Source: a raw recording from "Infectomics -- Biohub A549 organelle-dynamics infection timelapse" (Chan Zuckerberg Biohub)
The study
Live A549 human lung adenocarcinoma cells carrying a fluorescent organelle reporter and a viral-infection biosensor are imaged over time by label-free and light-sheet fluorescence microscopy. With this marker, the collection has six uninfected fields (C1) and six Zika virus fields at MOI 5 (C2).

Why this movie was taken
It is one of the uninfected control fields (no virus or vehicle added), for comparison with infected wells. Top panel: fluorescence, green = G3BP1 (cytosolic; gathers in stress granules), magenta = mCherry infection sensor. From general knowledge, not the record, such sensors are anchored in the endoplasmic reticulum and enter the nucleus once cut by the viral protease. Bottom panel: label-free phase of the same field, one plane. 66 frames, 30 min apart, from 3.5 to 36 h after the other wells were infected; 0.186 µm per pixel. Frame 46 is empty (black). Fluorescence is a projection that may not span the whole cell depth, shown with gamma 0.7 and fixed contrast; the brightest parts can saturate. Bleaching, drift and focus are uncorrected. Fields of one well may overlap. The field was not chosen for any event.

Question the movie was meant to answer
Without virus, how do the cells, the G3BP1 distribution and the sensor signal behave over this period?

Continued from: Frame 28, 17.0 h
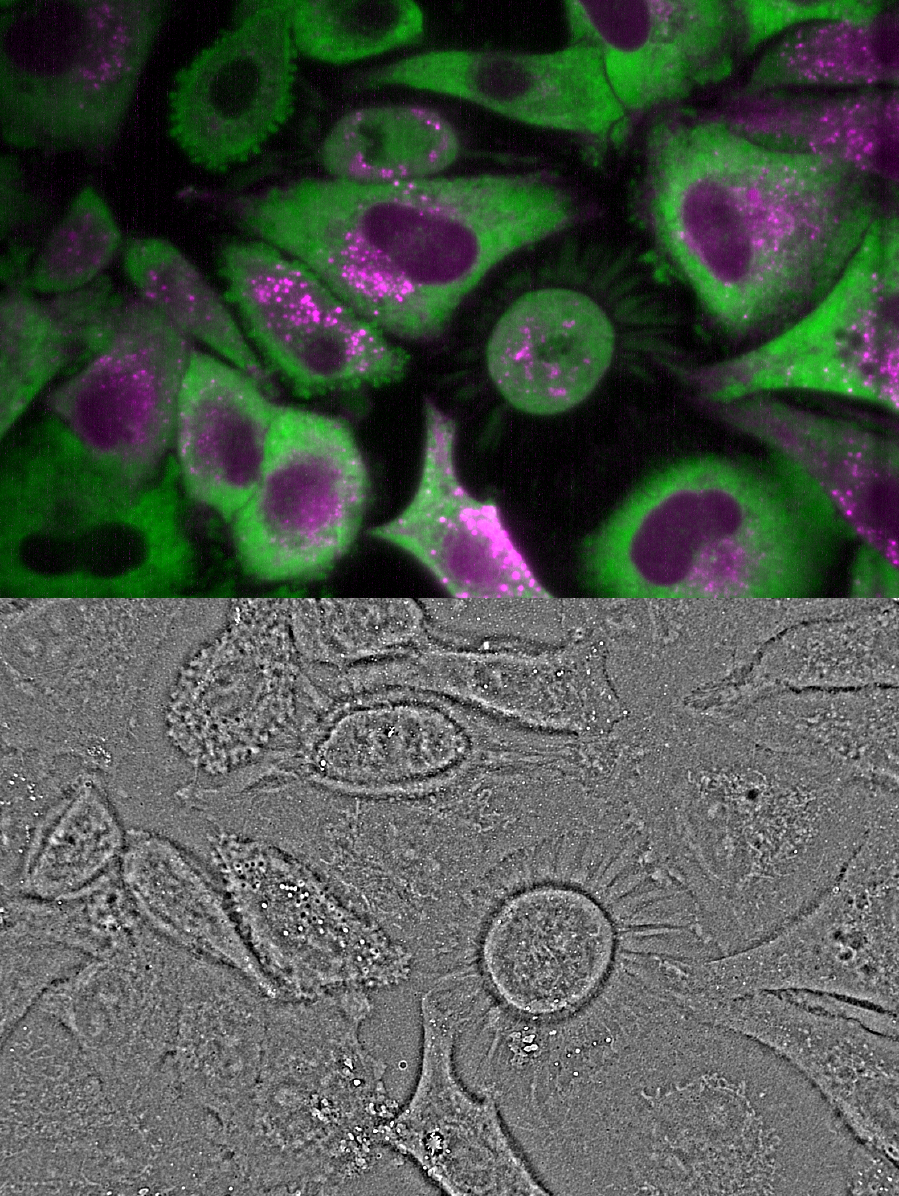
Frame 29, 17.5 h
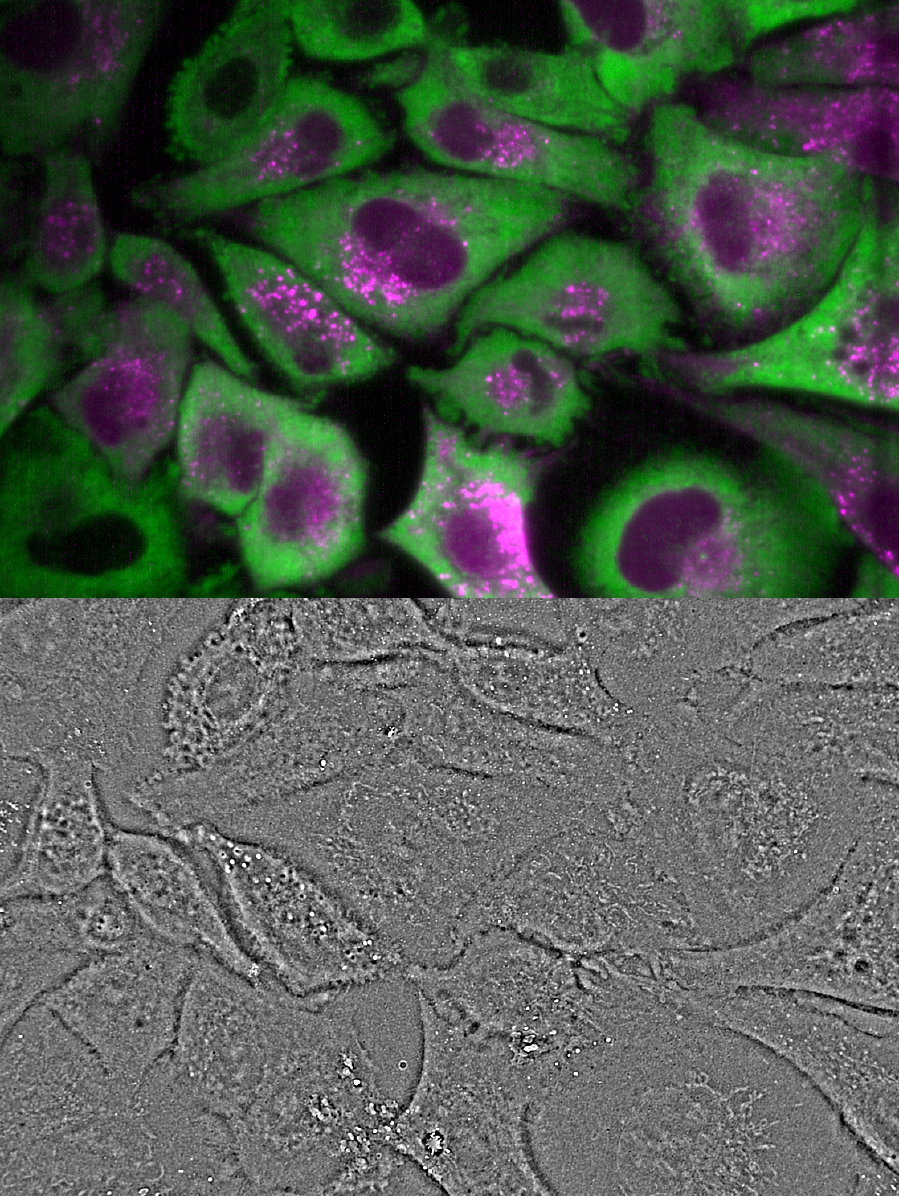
Both cells that had rounded up complete division within 30 minutes, confirming the mitosis reading. The large round cell is replaced by two daughters meeting along a dark border, and the upper paired cell by two well-separated ones. G3BP1 is again excluded from all four nuclei, so their envelopes have probably re-formed.

The upper daughters are further along: their nuclei are full and oval, and face each other, with sensor puncta on the outer sides. This fits vesicles gathering around centrosomes left at the old spindle poles. The large cell's daughters still have small, curved nuclei, as expected before chromatin decondenses and nuclei swell, and the lower daughter's free edge is ragged with protrusions as it respreads. G3BP1 looks brighter in all four, supporting cell height, not loss, as the cause of the earlier dimness.

The triangular cell's blebs largely subside again, and the lower paired cell's nucleus regains its crease. No dividing or newborn cell forms G3BP1 granules; the one juxtanuclear focus, in the large, flat lower cell, persists. Nuclear mCherry shows no clear rise.

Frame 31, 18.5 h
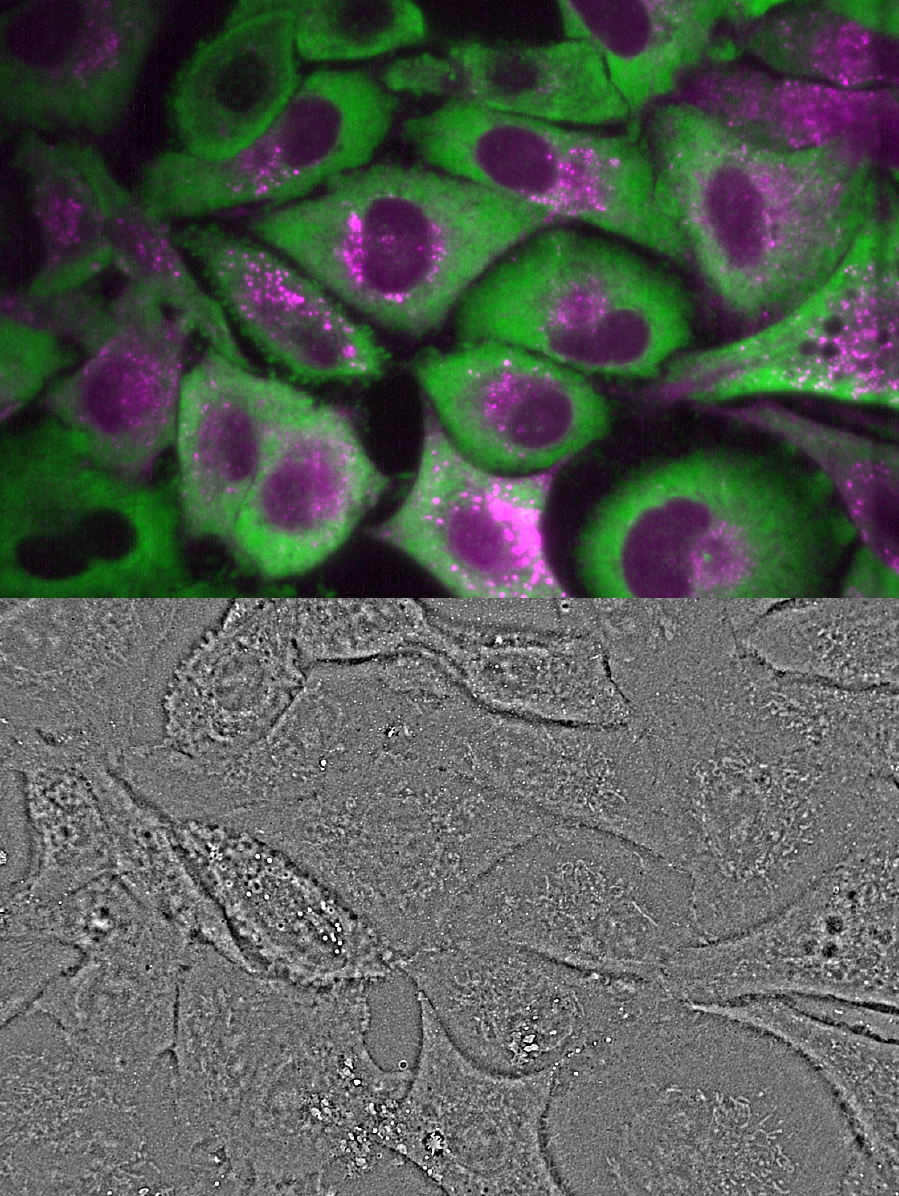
The four new daughter cells complete nuclear re-formation and settle into interphase. In the large cell's daughters, the small, curved nuclei swell mostly by 18.0 h, as nuclear import and chromatin decondensation would produce. By 18.5 h they are full, and the upper one curves around a cluster of sensor puncta. This recreates the mother's indented nucleus, so the perinuclear organelle cluster, probably centred on the centrosome, may shape it. Their ragged free edges become smooth as respreading finishes. The other two daughters also enlarge their nuclei and keep their puncta on opposite, outer sides.

The lower paired cell's creased nucleus becomes round, with puncta spread around its rim. This resembles the earlier prophase-like state, but this nucleus has smoothed before without division.

Blebbing returns in the triangular cell while it eases along much of the second blebbing cell, which argues for cell-specific, reversible contractility rather than a shared imaging injury. The cell at the right edge still carries the round compartments lacking G3BP1 that it has had since about 11 h, now as a group of several, probably swollen endolysosomes or macropinosomes. The sensor channel brightens slightly at 18.5 h, but cell-free gaps brighten with it, so this is an imaging offset, not cleavage. G3BP1 shows no stress-granule pattern.

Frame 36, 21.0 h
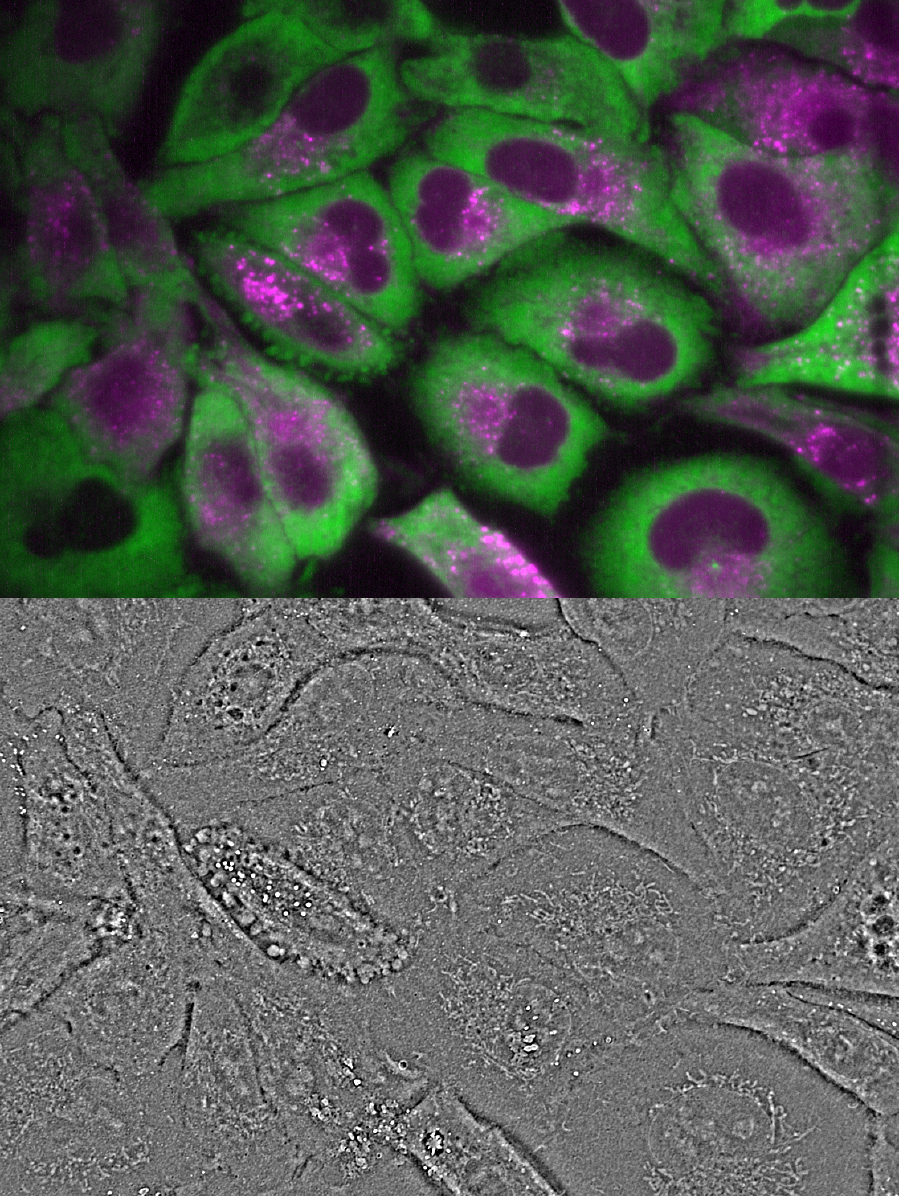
The lower paired cell divides, so its round nucleus with puncta around the rim was probably prophase after all, and the caution at 18.5 h proves unnecessary. Puncta encircle the nucleus at 19.0 h. By 19.5 h the cell has rounded, and G3BP1 fills the former nuclear space except for a central band, probably the chromosome plate. Puncta lie in groups on both sides, perhaps following the spindle poles, so both daughters receive a share.

Two daughters are separate by 20.0 h. Their nuclei then swell into lobed shapes bent around the puncta clusters on their outer sides. In the lower daughter of the former large round cell, a round nucleus also becomes indented beside its puncta. Both changes support the idea that a centrosomal organelle cluster shapes the nucleus.

The triangular cell is smooth at 20.0 h but blebs strongly again by 21.0 h, while the second blebbing cell becomes smooth and spreads, so blebbing is reversible in both. G3BP1 shows no stress-granule pattern, and interphase nuclear mCherry shows no clear rise.

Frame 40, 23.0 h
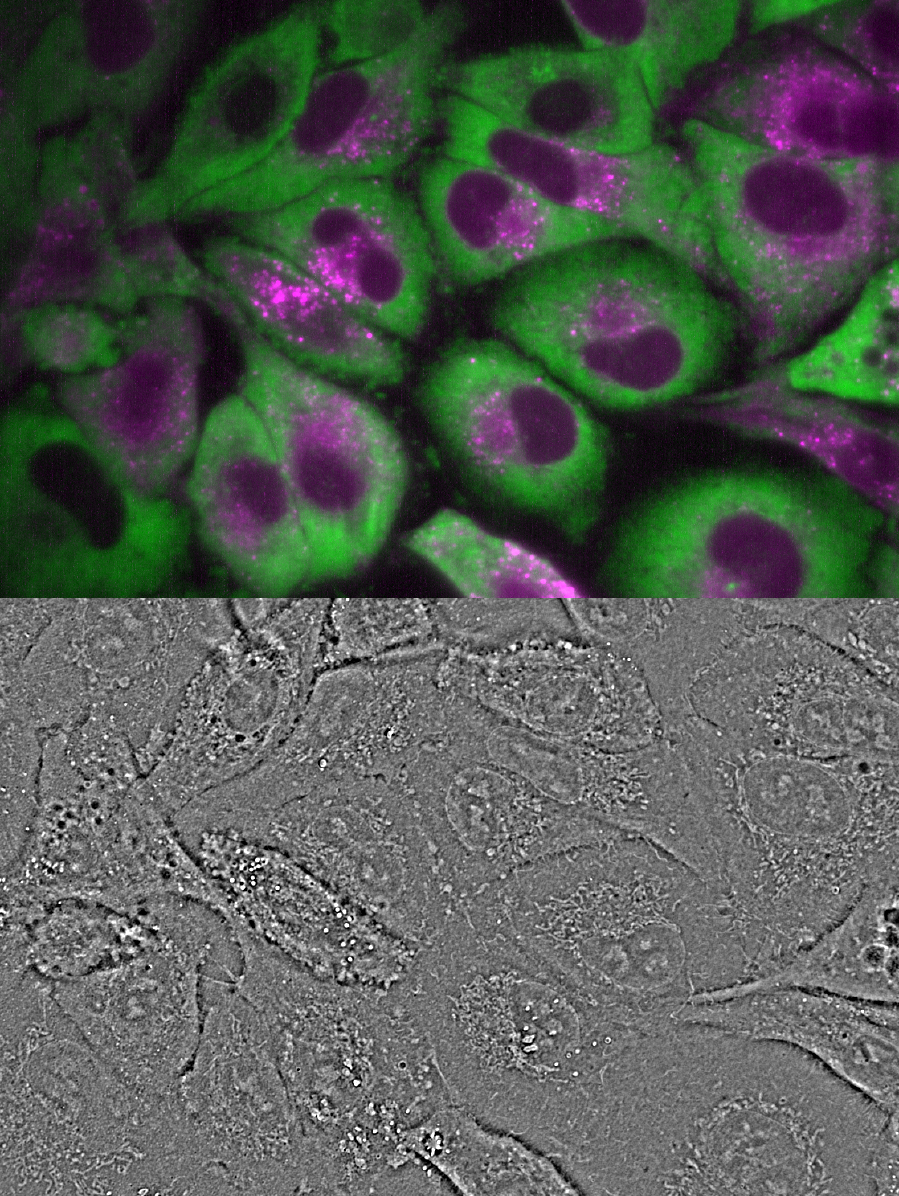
The nuclei of the two daughters from the latest division take opposite paths, even though both began lobed. One becomes smooth and rounded by 21.5 h, keeping only a shallow face toward its sensor puncta. In the sister beside the triangular cell, the cleft deepens until two rounded compartments flank the puncta by 22.0 h, and both are still there at 23.0 h. A thin out-of-plane bridge or two separate nuclei are both possible. No new division causes this, so organelle pressure or cytoskeletal constriction is likelier. A perinuclear cluster therefore may shape a nucleus, but it does not force the same outcome.

The triangular cell's blebs shrink again, while an upper-island cell that was smooth and spread becomes compact with beaded borders by 22.5 h, consistent with renewed contractility. By 23.0 h a small, mottled patch of brighter G3BP1 lies beside its nucleus. Near the left margin, a stretched cell retracts into a compact, irregular form around 22.0 h yet retains G3BP1; mitotic rounding or early injury remains undecided. The large, flat cell in the lower open space keeps its one G3BP1 focus in the nuclear indentation, and no cell shows dispersed stress granules. Nuclear mCherry shows no convincing rise.

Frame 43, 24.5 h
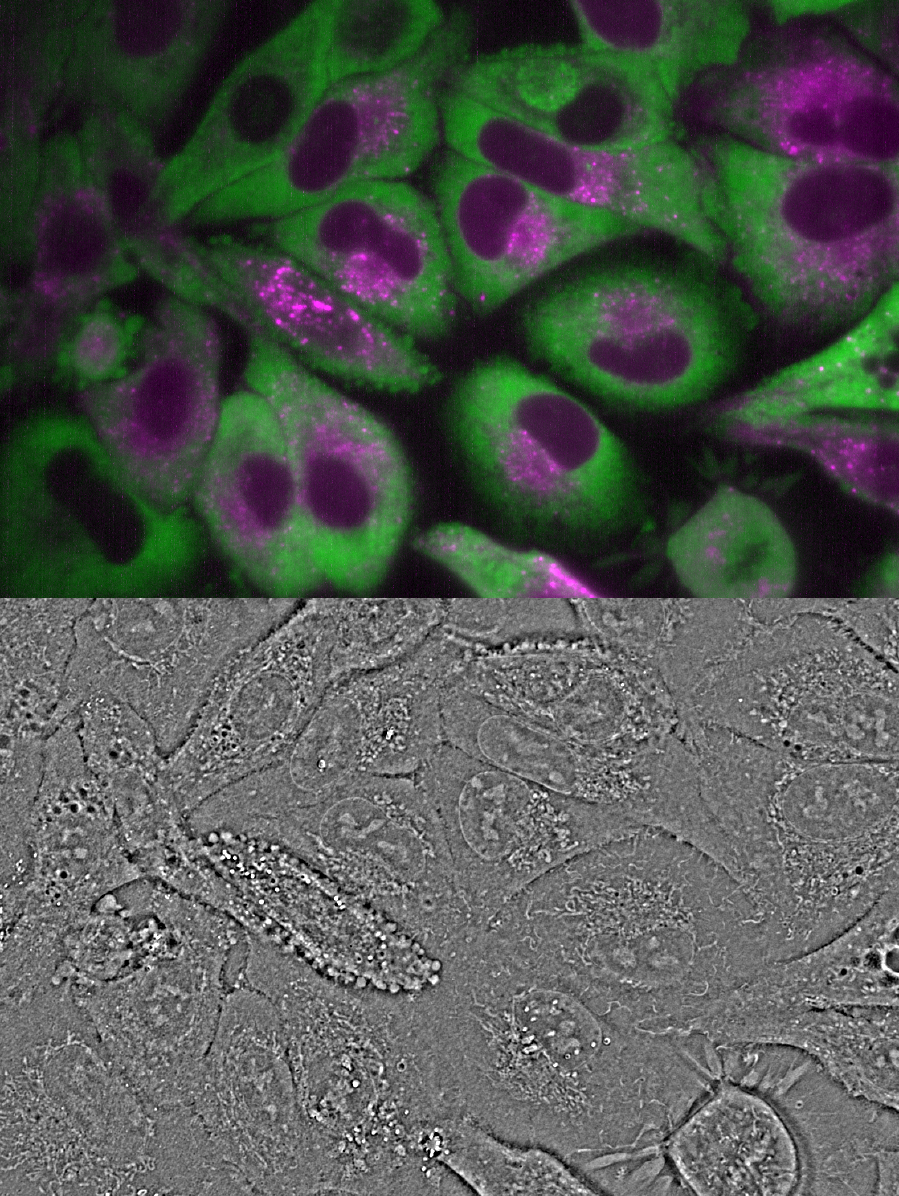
Another cell enters mitosis as the large, flat cell in the lower open space rounds up within 30 minutes. It is spread with a clear nucleus at 24.0 h, but by 24.5 h it sits on radial retraction fibres and G3BP1 fills its former nuclear space around a darker centre, probably chromosomes. Its nucleus had lost its indentation by 24.0 h, possibly an early prophase change. The single G3BP1 focus, last seen at 24.0 h, is not visible in the rounded cell, though part of it is out of view.

In the sister beside the triangular cell, a broad bridge again joins the two nuclear compartments. This argues against two separate nuclei and makes the deep cleft reversible.

The compact cell near the left margin shrinks further into an irregular, blebbed form without dividing, so injury or early apoptosis is now likelier than mitosis, although it retains G3BP1.

In an upper-island cell, the small G3BP1 patch has become a round, mottled area about 11 µm across by 23.5 h, beside the nucleus. It is far too large for a stress granule. Phase shows granular texture there but no rimmed, phagosome-like body, and this cell's free edge is beaded with blebs. Blebs or ruffles piling cytoplasm up on its upper surface are therefore a good candidate; overlap, a condensate or engulfed material remain possible.

The triangular cell blebs strongly again. Interphase nuclear mCherry shows no clear rise.

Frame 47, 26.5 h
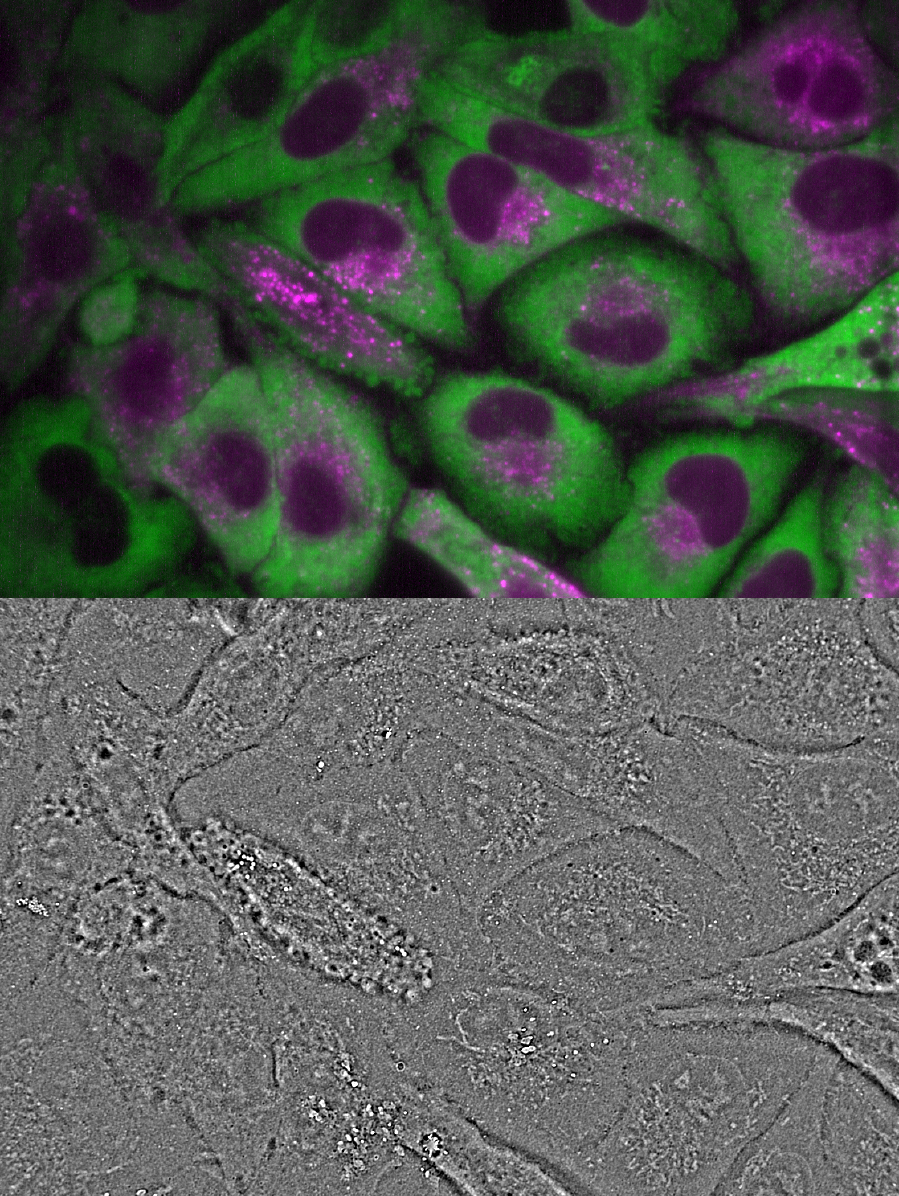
The cell that had rounded up divides and its daughters return to interphase, confirming mitosis. By 25.0 h two spread daughters already exclude G3BP1 from small nuclei, so chromosome segregation, cytokinesis and envelope re-formation all fit within 30 minutes. Nuclear swelling is slower: the fully visible daughter's nucleus enlarges through 26.5 h and becomes indented where its sensor puncta gather, as in earlier daughters.

In the lower daughter of the former large round cell, the nucleus and puncta cluster turn together, suggesting that they are mechanically coupled. Beside the triangular cell, the once deeply cleft nucleus regains a smooth bean shape, while the sensor-poor cell at lower left pinches its nucleus into two lobes without rounding.

The shrunken cell near the left margin is now a smaller, smoother body. It still holds G3BP1, so it has not lysed, and dying is possible but not shown. The mottled G3BP1 patch in the upper-island cell shrinks to an irregular remnant. That fits a surface protrusion or condensate subsiding as well as digestion of engulfed material, and movement out of the projection is possible. No stress-granule pattern or clear rise in nuclear mCherry appears.

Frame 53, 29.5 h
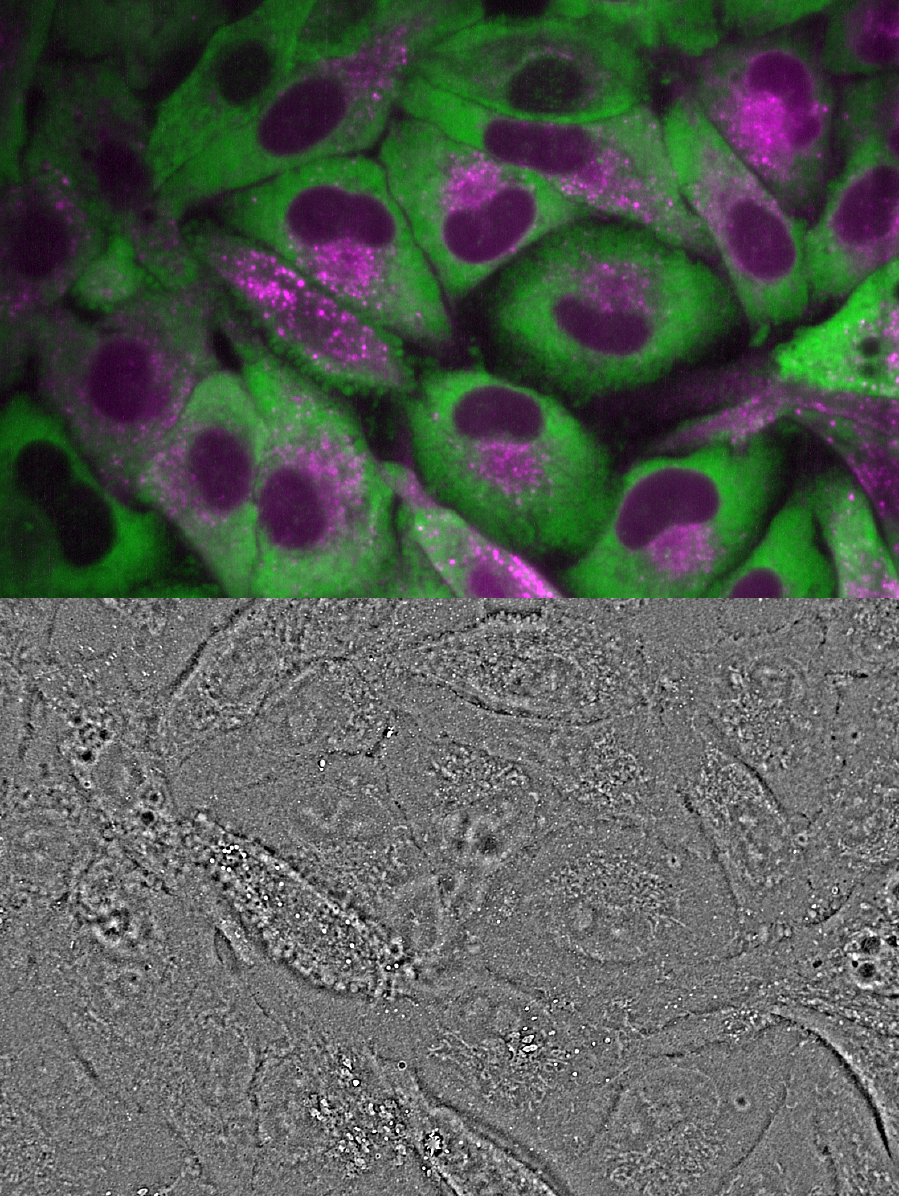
Two more cells divide at the right side, so the culture still cycles despite crowding. The upper one, whose nucleus looked two-lobed at 26.5 h, is round by 27.0 h and is probably two cells by 27.5 h, so this shape did not prevent mitosis. The visible daughter again curves its nucleus around a dense sensor cluster. The large cell below it contracts by 28.0 h, with a dark band, probably chromosomes, crossing its G3BP1. By 28.5 h it has divided; puncta overlie the visible daughter's re-forming nucleus, then clear to its rim by 29.0 h. That transient overlap would be misleading if read as sensor cleavage.

In a central cell, the puncta cluster and nuclear indentation swing round together, supporting mechanical coupling. The vacuolated, G3BP1-rich cell withdraws its long process by 28.0 h, probably through adhesion release and contraction.

The upper-island cell's G3BP1 patch is faint at 27.0 h and gone by 28.0 h, so it was transient; its nature stays open. A single small G3BP1 focus now sits inside the sensor cluster of the visible daughter of the cell that divided at 25.0 h. Its mother had one in the same place, so the feature may be tied to the centrosome region. The triangular cell still has blebs. G3BP1 shows no stress-granule pattern, and interphase nuclear mCherry shows no clear rise.

